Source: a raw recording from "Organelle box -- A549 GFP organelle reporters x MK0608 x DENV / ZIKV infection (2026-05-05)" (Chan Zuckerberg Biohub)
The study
Live human A549 lung adenocarcinoma cells, each well carrying one GFP organelle marker and one mCherry virus reporter, are imaged with or without dengue (DENV) or Zika virus, and with MK-0608, an inhibitor of viral genome replication, or its solvent DMSO.

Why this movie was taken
It is an uninfected, DMSO (vehicle) control; the uninfected comparison well, B3, received 30 µM MK-0608. Top left: GFP-SEC61B (endoplasmic reticulum), maximum projection that may not span the cells' full depth. Top right: label-free phase, one plane. Bottom left: mCherry pAL40, a DENV infection sensor; from general knowledge, not the record, such sensors are anchored in the endoplasmic reticulum and move into the nucleus once cut by viral protease. Bottom right: merge, GFP green, mCherry magenta. Spinning-disk confocal, 0.353 µm per pixel, gamma 0.7, fixed contrast; the brightest parts can saturate. Only 4 frames, at 0, 6, 12 and 18 h after the first, so cells can move, divide or detach unseen between frames. No correction for bleaching, drift or focus. Fields may overlap and are not independent replicates. Not selected for what it shows; may be uneventful.

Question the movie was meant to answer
Without virus or antiviral, how do the cells, the SEC61B signal and the sensor's distribution look over 18 h, and does anything change?

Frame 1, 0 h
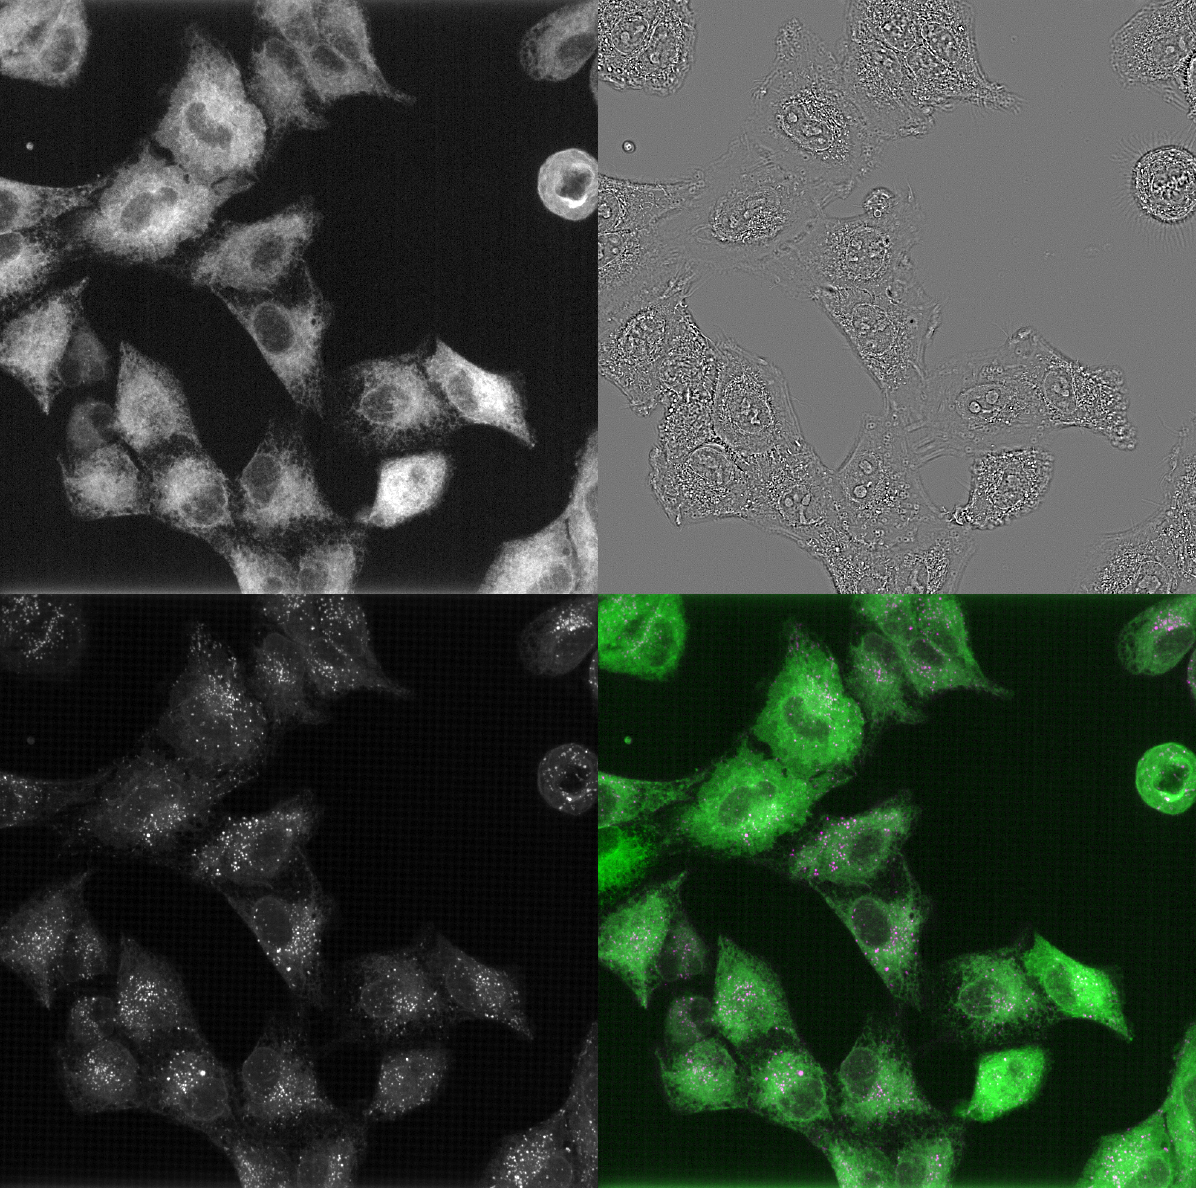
These A549 lung carcinoma cells carry two reporters of one membrane system. SEC61B is a tail-anchored subunit of the translocon, the channel that passes new proteins into or across the endoplasmic reticulum, so GFP-SEC61B outlines that organelle: nuclear envelope, dense perinuclear ER and finer network reaching the cell edge. Dengue and Zika remodel ER membranes to replicate; here, without virus or drug, the cells set the baseline for growth, ER shape and sensor leakiness.

At the start the cells look healthy and subconfluent, about 28 of them covering roughly half the field in touching chains. SEC61B rims the nuclei, two of them already bent or lobed, and forms a lacy network in the thinner margins; its level differs several-fold between neighbours, probably from uneven expression. One round cell, ringed by fine retraction fibres, is almost certainly in mitosis: it keeps SEC61B and sensor out of an irregular central zone where phase shows dense chromosome-like bodies, as expected when ER is held outside the spindle (PMC9066052).

The sensor gives a faint ER-like haze and nuclear rims. Most nuclei are only slightly dimmer than dense perinuclear ER and brighter than thin margins with equal SEC61B. A SEC61B-rich cell lacking sensor shows none over its nucleus, so the haze is not GFP bleed-through; it may be slight basal release or blur from ER above and below. Bright, often perinuclear puncta are not matched by SEC61B; they may be lysosomes, where mCherry stays fluorescent (PMC3931630), or aggregates, but no marker here distinguishes these.

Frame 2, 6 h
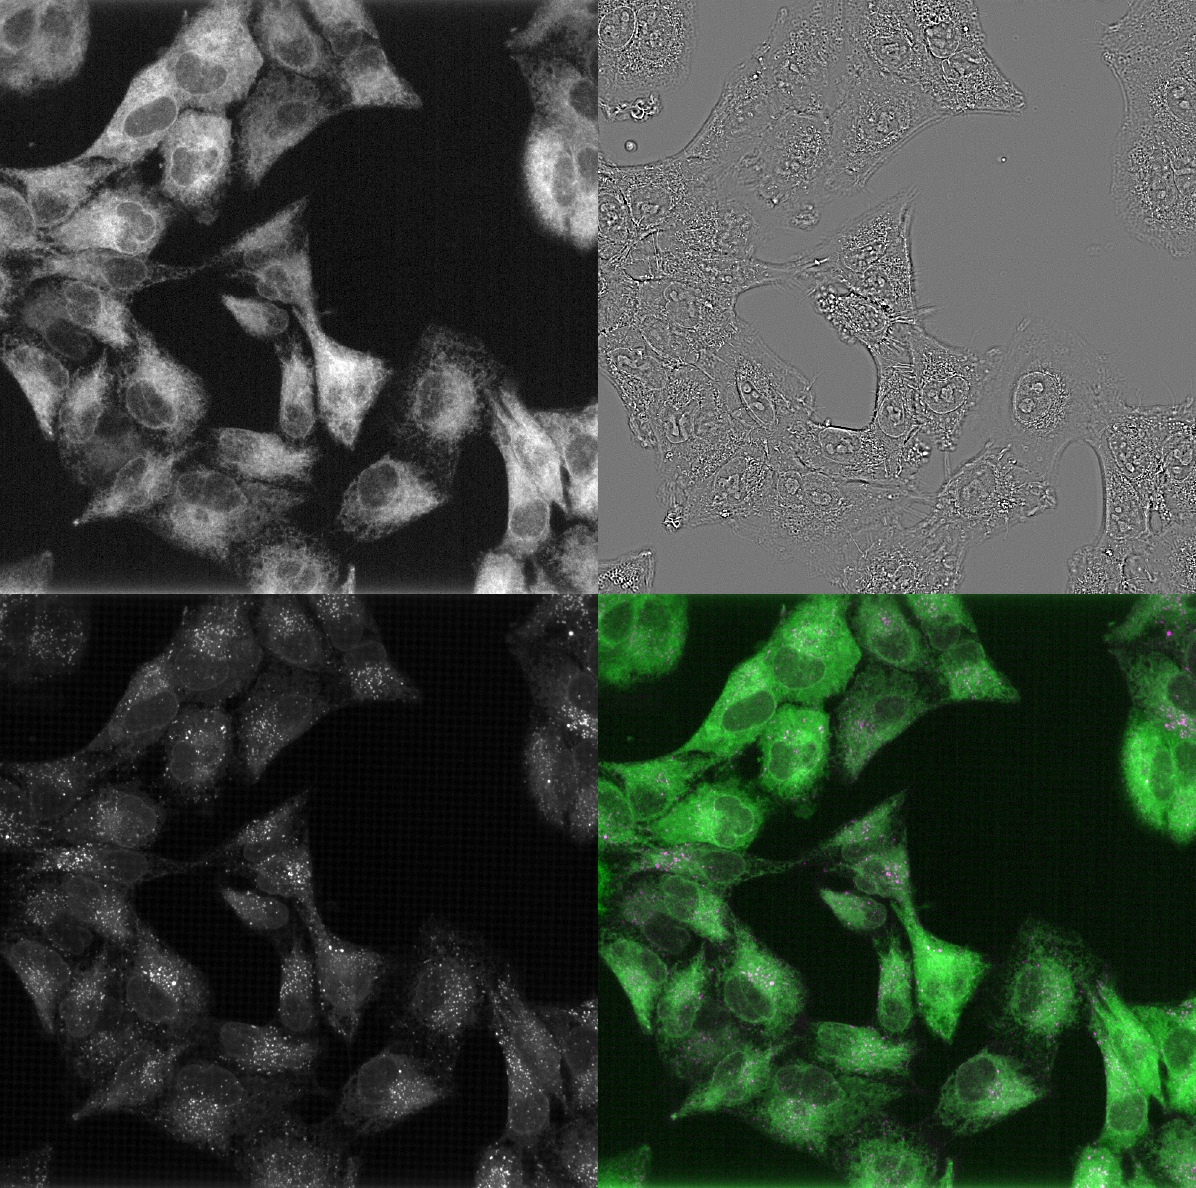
The culture is growing and rearranging while its ER keeps its form and the sensor shows no new nuclear release. About 39 cells are now in view instead of 28, more of them in the left and lower parts of the field, and many have changed neighbours. Division and crawling probably both contribute, since six unseen hours prevent tracing most individuals. The round mitotic cell is gone; spread, SEC61B-rich cells with closely spaced nuclei lie near its former position and could be its daughters, though migration could also have brought them there.

Some cells are drawn out into thin tails, and smooth concave edges line the open gaps, consistent with motile cells pulling on their contacts. ER follows these shapes into the processes. SEC61B still marks nuclear envelopes and peripheral networks, though no reporter here would reveal ER stress that left this shape intact. Lobed or folded nuclear envelopes recur, as can occur in this cancer line.

The sensor's diffuse haze is as before: nuclei remain slightly dimmer than the perinuclear ER, with no rise that would suggest protease-like release. Its puncta are as densely packed per cell area as at the start but on average about a fifth dimmer, so this pool may be turning over or being diluted as cells grow; bleaching could contribute.

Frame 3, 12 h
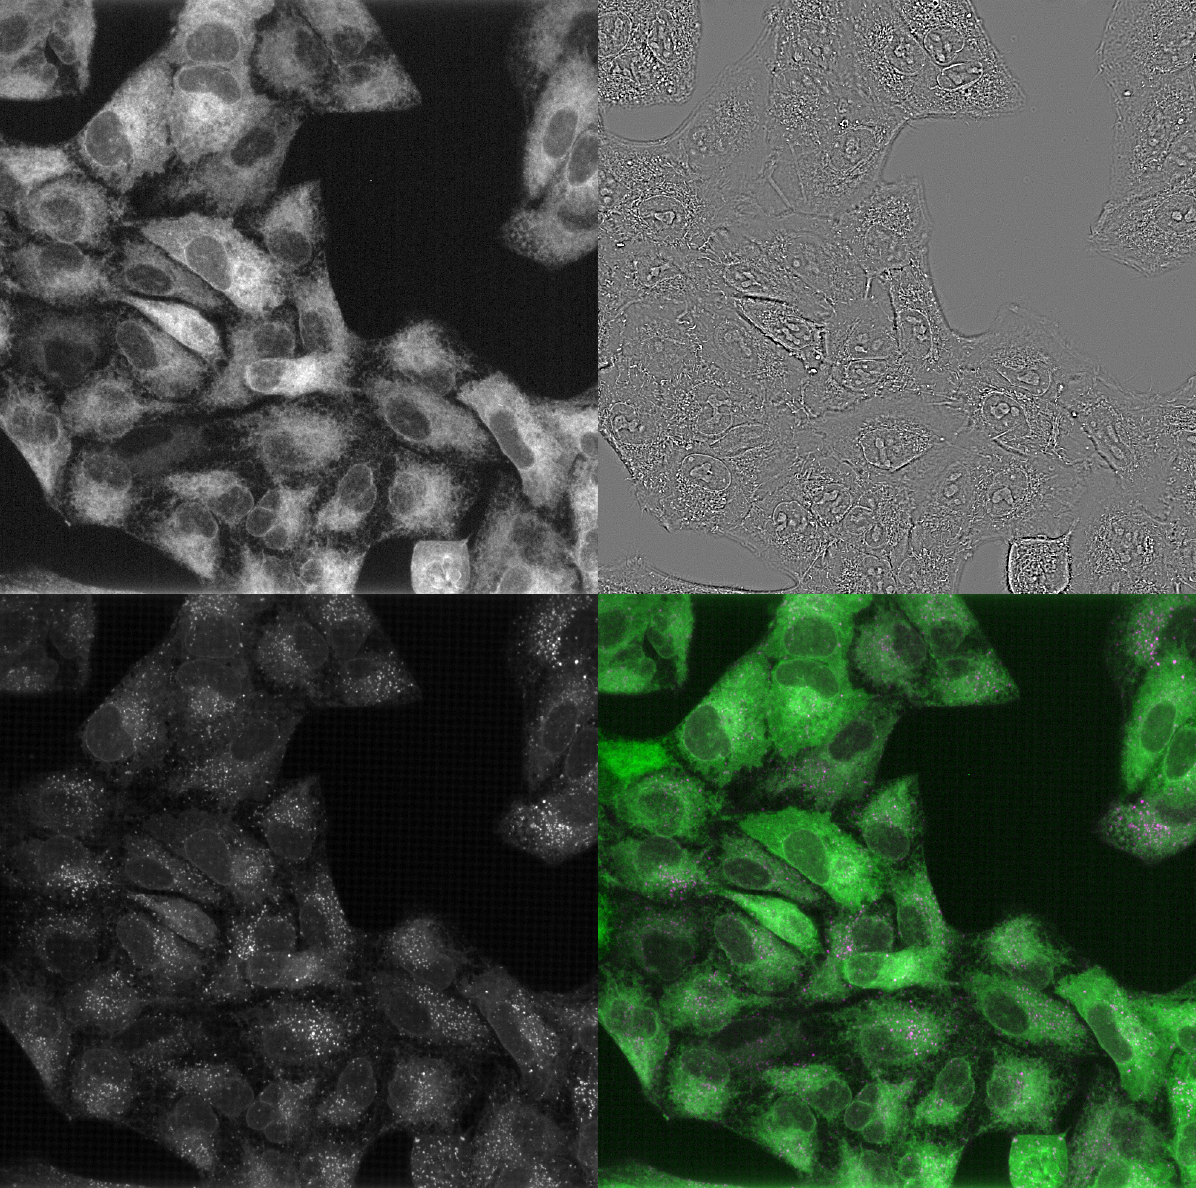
The cells are joining into a more continuous epithelial-like sheet, as expected of healthy A549 cells with room to spread. They now cover about three quarters of the field, up from a little over half, and number about 47. The enclosed gap in the centre has filled, the upper and central groups now meet, and the lower cells bridge toward their right-hand neighbours. More nuclei lie in the lower centre, so division probably adds to migration and spreading, though no division was caught. The large gap on the right persists behind a smooth, concave edge, probably a contractile margin under tension.

SEC61B still marks intact nuclear rims, dense perinuclear ER and sparse networks in the thin overlapping margins. One compact, angular cell beside the lower gap has concentrated SEC61B around small, rimmed compartments; it may be re-spreading after mitosis, abnormally nucleated or stressed.

Sensor puncta persist, slightly dimmer again. Nuclei still carry a low, even haze, usually a little below that of the perinuclear ER and no stronger relative to it than at 6 h. A slender central cell shows haze across its nucleus, but SEC61B does too, so overlying ER in a thick cell explains it better than cleavage.

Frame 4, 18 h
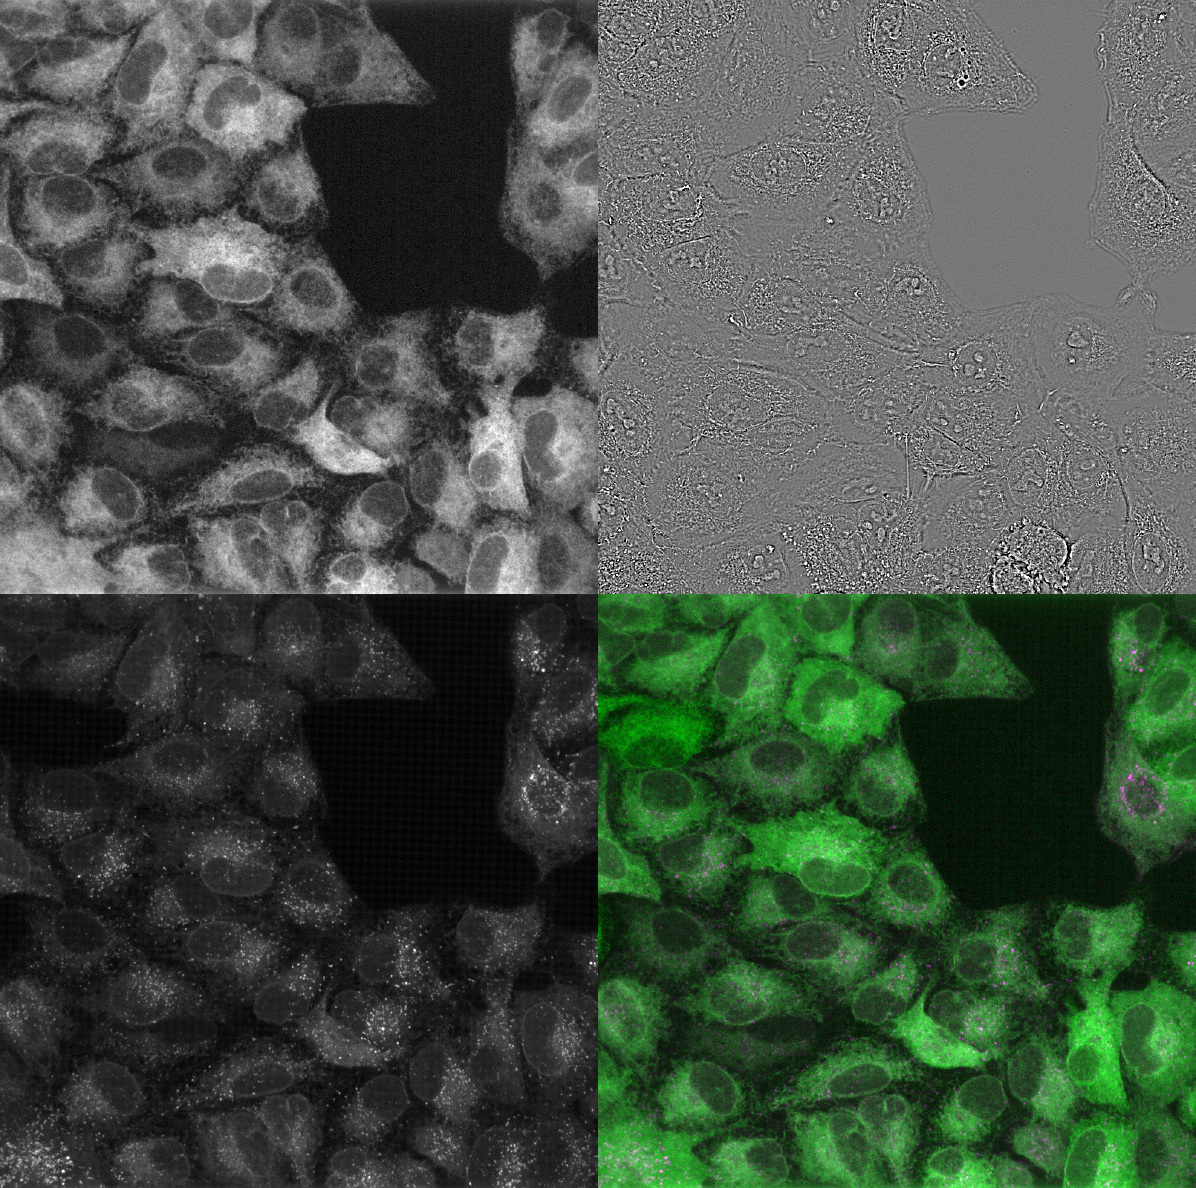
The cells have nearly joined into a continuous sheet, as expected for healthy growth without virus or drug. They now cover the open areas at the upper left, lower left and lower centre, partly through arrival of a very broad, SEC61B-rich, puncta-filled cell at the lower left. Cover rises from about 74 to 84% of the field although the count barely changes, at about 48, so spreading and migration explain this step better than added cells. Cells bordering the remaining gap have narrowed it, and one on its right bank extends a thin process toward the lower sheet.

ER architecture is unchanged: nuclear rims, perinuclear ER and marginal networks persist. Several nuclei are bent or lobed; one bright central cell has a bilobed or paired nucleus, so it could be binucleate.

Where the compact angular cell stood, phase now shows two adjoining rounded, coarsely granular bodies with blebbed margins, with dimmer SEC61B and no clear nuclear rim there. If they come from that cell, it has not simply re-spread; a dying cell breaking up or a late division could both look like this.

Sensor puncta ring one right-bank nucleus. Across the field puncta have dimmed by about a third since 0 h at similar density and without blurring, while the diffuse haze has not fallen. Nuclear haze is no higher than at the start. This control therefore shows crowding, rearrangement and fading puncta, with no evident rise in sensor release.

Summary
GFP-SEC61B marks the ER, from the nuclear envelope to thin peripheral networks. The sensor, in the design assumed here, stays on that membrane until viral protease frees its fluorescent part to enter the nucleus, as in a published reporter of this type (PMC9640912). Without virus, this system kept its organisation while the cells around it moved and became crowded.

At 0 h, spread A549 cells formed chains with open substrate between them, and one round cell was in mitosis by its phase-visible chromosomes and ER-free centre. By 6 h that cell was gone, neighbours had changed and cell number had risen. By 12 h the cells had closed the central gap and joined into a more continuous sheet. By 18 h they had filled the left and lower spaces and narrowed the remaining gap on the right. Cover rose from about 48 to 58, 74 and 84% of the field. Cells counted by eye, including those cut by the edge, rose from about 28 to 39, 47 and 48, so the last step was mainly spreading and migration; division and immigration cannot be separated at six-hour intervals. SEC61B kept marking nuclear rims, dense perinuclear ER and marginal networks. The sensor kept its ER-like haze, but its puncta dimmed by about a third.

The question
The movie largely answers it for this field. All four frames show mostly healthy cells; the main change is increasing crowding between 0 and 18 h. SEC61B varies strongly between cells, its mean level falls by only about 8%, and I see no consistent collapse or rearrangement of the ER. Sensor-positive nuclei are not empty: in sampled nuclei the haze is about 0.75 to 0.87 of that in puncta-free perinuclear ER, and it shows no net rise over 18 h. Widespread spontaneous release is therefore not evident, but infected cells must be judged against this low nuclear baseline, which could be slight release or out-of-focus ER. The hazy nucleus at 12 h also carries SEC61B haze and is better explained by overlying ER. One MK-0608 field showed similar crowding (54 to 86% cover) and puncta dimming, but a single field cannot establish the drug's effect. Rare or brief events could be missed, and the effects of virus or of DMSO itself require other wells, including a no-DMSO control.

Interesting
First, some SEC61B-bright cells show almost no sensor, notably at the left edge at 0, 12 and 18 h, while others have dim SEC61B. Uneven transgene expression or silencing is likely, and sensor-poor cells could be miscounted as uninfected. Such cells also lack the nuclear haze, which argues against GFP bleed-through. I am fairly confident; flow cytometry and viral-antigen staining in an infected well would test it.

Second, sensor puncta lack matching SEC61B and fade while the ER haze does not, at similar density and without loss of sharpness. The same fading appears in two other fields of this well and one of the MK-0608 well, so it is not peculiar to this field. Puncta could be mCherry surviving in lysosomes, as it can (PMC3931630), or aggregates, slowly cleared or diluted by growth; bleaching of a poorly replenished pool is also possible. The trend is clear but its cause is not; LAMP1 staining or LysoTracker, with and without bafilomycin, and a field imaged only at 18 h would help.

Third, several nuclei are lobed, bent or paired at every time, including 0 h when much of the field is open, so crowding cannot be the only cause. Division errors or ordinary A549 variability remain possible. The shapes are clear, but binucleation is uncertain because projection can overlap neighbours. DNA and lamin labels with imaging every 5–10 minutes would show how they arise.

